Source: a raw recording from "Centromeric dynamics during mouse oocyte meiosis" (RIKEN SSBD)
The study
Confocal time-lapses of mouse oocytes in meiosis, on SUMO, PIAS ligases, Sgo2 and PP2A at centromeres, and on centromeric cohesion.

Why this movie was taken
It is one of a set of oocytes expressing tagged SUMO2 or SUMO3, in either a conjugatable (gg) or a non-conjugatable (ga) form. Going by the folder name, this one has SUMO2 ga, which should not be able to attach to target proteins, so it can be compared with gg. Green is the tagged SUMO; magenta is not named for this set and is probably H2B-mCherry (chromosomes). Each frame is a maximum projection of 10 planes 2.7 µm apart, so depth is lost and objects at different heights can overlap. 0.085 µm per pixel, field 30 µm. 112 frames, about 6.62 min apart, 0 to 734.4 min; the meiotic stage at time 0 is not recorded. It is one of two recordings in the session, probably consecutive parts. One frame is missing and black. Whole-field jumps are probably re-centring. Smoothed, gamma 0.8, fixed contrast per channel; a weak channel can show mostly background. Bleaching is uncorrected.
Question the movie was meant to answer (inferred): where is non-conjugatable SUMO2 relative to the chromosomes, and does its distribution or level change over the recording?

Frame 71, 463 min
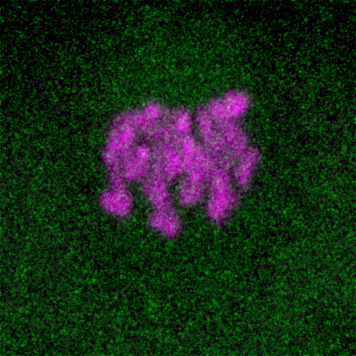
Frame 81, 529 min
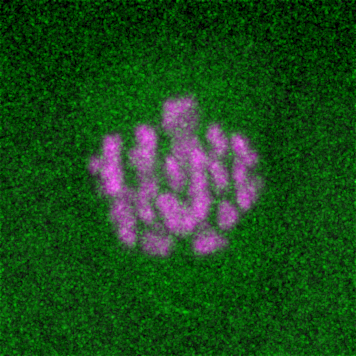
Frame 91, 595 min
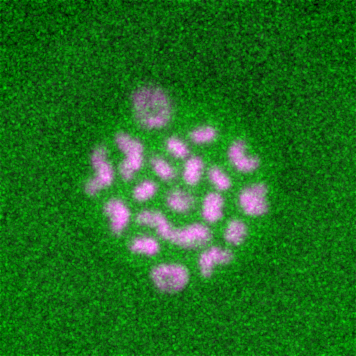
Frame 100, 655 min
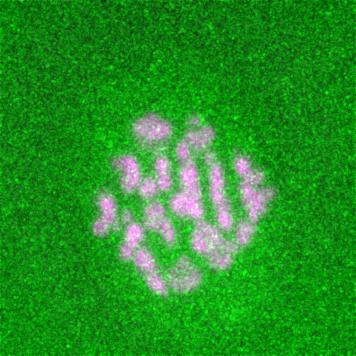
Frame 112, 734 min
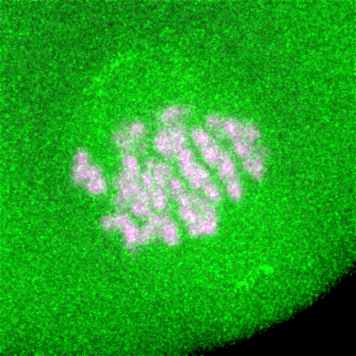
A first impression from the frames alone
Non-conjugatable SUMO2 collects as a row of patches where the spindle poles should be. Seen: small SUMO2 ga patches lie beyond the chromosomes at 397 and 417 min, again at 648 min on one side, and as an arc from 688 min. At 708 min several separate patches lie in a line roughly 8 µm wide, across the direction of the rods, and weaker ones occur at the opposite edge. Established: acentrosomal mouse spindles have broad poles with several microtubule-organising centres, which would look like this row. Inference: SUMO2 that cannot form an isopeptide bond may still be held at poles by proteins with SUMO-interacting motifs. The first patches appear while the overall signal is still low, so a high SUMO2 level is not needed for them. Aggregates of the expressed protein carried to poles are an equal alternative, and the poles themselves are unlabelled.

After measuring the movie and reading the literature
SUMO2 that cannot attach gathers at spindle ends
In three of four mouse eggs carrying a SUMO2 thought unable to attach to other proteins, small bright clumps of it appear towards the ends of the region where the chromosome-dividing spindle lies, but no marker for the spindle ends was imaged and what holds the clumps there is untested.

No marker for tubulin or poles was imaged, and the matched control, SUMO2 gg, was not opened. What follows is therefore about position, in 3 of 4 SUMO2 ga oocytes, not about cause.

A mouse oocyte spindle has no centrosomes; several microtubule-organising centres share each broad pole (established). The first reader saw non-conjugatable SUMO2 as a row of patches where such poles should be. The patches are real. From frame 97 to 112 I found 32 and no negative counterparts. All lie more than 8 um from the chromosome centroid along the plate normal, where half of the searched area lies, and they recur in the adjacent frame in 41 of 60 tests against 11 of 124 for distant frames. At 708 min they form a row about 8 um wide. Seven of the 32 are at the opposite end. Green fills a barrel around the chromosomes and the patches cap it. They have no red counterpart.

Some measurements limit this. Frames 78-96 have almost no patches. In the early part only three pass z 6, among them 397 and 417 min. A bright spot also lies over the chromosomes at frames 101-102, a region that my mask excludes. Projection of planes 2.7 um apart loses depth and may cause flicker.

In SUMO2 ga oocytes L1 and L2, 39 of 42 and 42 of 45 patches lie beyond 8 um, in L1 split evenly between ends. L4, the same construct, shows none above chance, dim in meiosis I and bright in meiosis II. SUMO3 ga (one) and SUMO3 gg (one) show none in meiosis I; SUMO3 gg, edge-on, has foci on the chromosomes instead. These numbers cannot show that ga or SUMO2 is required.

Position at spindle poles is the best reading (inference, about 80%). Binding to a pole protein and carried aggregates or vesicles are about equally likely. A confound remains: the three oocytes with patches did not divide or seem to split into two large lobes, while the three without separate their chromosomes. Expression cannot be compared, since contrast is set per movie.

The nearest opened paper places SENP3, a SUMO-2/3 protease, with gamma-tubulin in mouse oocytes; another puts endogenous SUMO-2/3 on chromosomes. Live SUMO2 ga foci at spindle ends were not found in print, but the source paper and Fig. S1C were unavailable. Decisive tests: pericentrin co-imaging, tag alone, SUMO2 gg, and a ga form that cannot bind SUMO-interacting motifs.

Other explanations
1. Noise in clipped dim frames. Explains scattered peaks (L4: 36 with z>5, 14 beyond 8 um, recurrence 13/70 adjacent, 50/291 distant) but not main 97-112, L1 or L2 (41/60, 52/83, 65/89 adjacent; 11/124, 52/337, 101/349 distant). Rejected for the main claim; still possible for most dim-frame peaks.

2. Aggregates or endomembrane/lysosome clusters gathered at poles by transport. For: few compact spots, variation between oocytes, a spot over the chromosomes at 101-102. Against: a row aligned with the spindle end. Not excluded, about 45%.

3. Autofluorescence or bleed-through. Against: no red counterpart in main 97-112 (0.0293 in, 0.0294 out) or L1 (0.0136, 0.0148). Slightly for: red is a little higher at the patches in L2 (0.0131, 0.0109) and main 56-76 (0.0060, 0.0049), though it is also higher at noise peaks in L11 and L15. About 10%.

4. Abnormal oocytes or strong expression. For: main has not divided by 734 min, and L1 and L2 appear to split into two large lobes, whereas L4, L11 and L15, without meiosis I patches, separate chromosomes. A real confound, 3 against 3. Patches start in L1 and L2 before the split. Expression cannot be compared because contrast is set per movie.

5. Crowding or organelle exclusion. Could make the green barrel, but hardly discrete foci at its ends.

6. Controls missed them. L4 and L11 are dim in meiosis I and partly end-on. L15 is edge-on at frames 80-96 with 2 weak peaks, about 5 um out, none above z 6. Over frames 22-96 L15 has 15 of 25 weak peaks beyond 8 um (expected 0.49), with recurrence no better than for distant frames (10/46, 37/191), and L11 8 of 17 (0.44; 9/34, 25/136).

7. Projection. Maximum projection of 10 planes 2.7 um apart can overlay objects from other depths, clip spots between planes (flicker) and raise noise peaks. It cannot easily place 32/32, 39/42 and 42/45 towards the ends, but it does prevent proof that a patch is at pole depth.

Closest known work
PMC4616058 (opened, passages read) is nearest: in mouse oocytes SENP3, a SUMO-2/3 protease, is closely associated with gamma-tubulin during meiosis; gamma-tubulin and Aurora A are at poles; its discussion says SUMO-1 localises to the spindle and SUMO-2/3 is more concentrated at centromeres. Same: SUMO-2/3 machinery at poles. Different, and left as new: live foci of a supposedly non-conjugatable SUMO2 towards the spindle ends.

PMC11496499 (opened, passages read): endogenous SUMO-2/3 immunostained on chromosomes through mouse oocyte meiosis; poles not mentioned in the passages read.

PMC12077520 (opened; search for centrosome, spindle, pericentrin and non-conjugatable terms found no match; abstract opening): SUMO2/3 binds some proteins outside the SIM groove. Mechanism only.

PMC5222697 (not opened; abstract opening): worm oocyte SUMO network with SUMO-interacting motifs at the ring complex; not poles, not mouse.

PMC7072534 (opened, no SUMO text).

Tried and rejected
A sigma 2.5 spot detector was too permissive in dim clipped frames, so I used sigma 4 plus position and recurrence. Even at sigma 4, L2 gave 17 negative peaks beyond 5 without the green-region gate and 0 with it. Checks returned nothing and a check crashed at an image-edge slice; none is used as evidence. Bright meiosis II spindles: L4 frames 97-112 and L11 frames 101-112 each have one peak above z 5, none above 6. The bright arc in SUMO3 gg (L15, frames 103-107) beside the chromosome mass after anaphase I may be a pole, midzone remnant or other structure; the detector there has 28 negative peaks, so its counts are not used. It could mean that conjugatable SUMO3 also marks a spindle-linked structure later. SUMO2 gg (L24, 15 frames) was not opened because the five-movie limit was used.

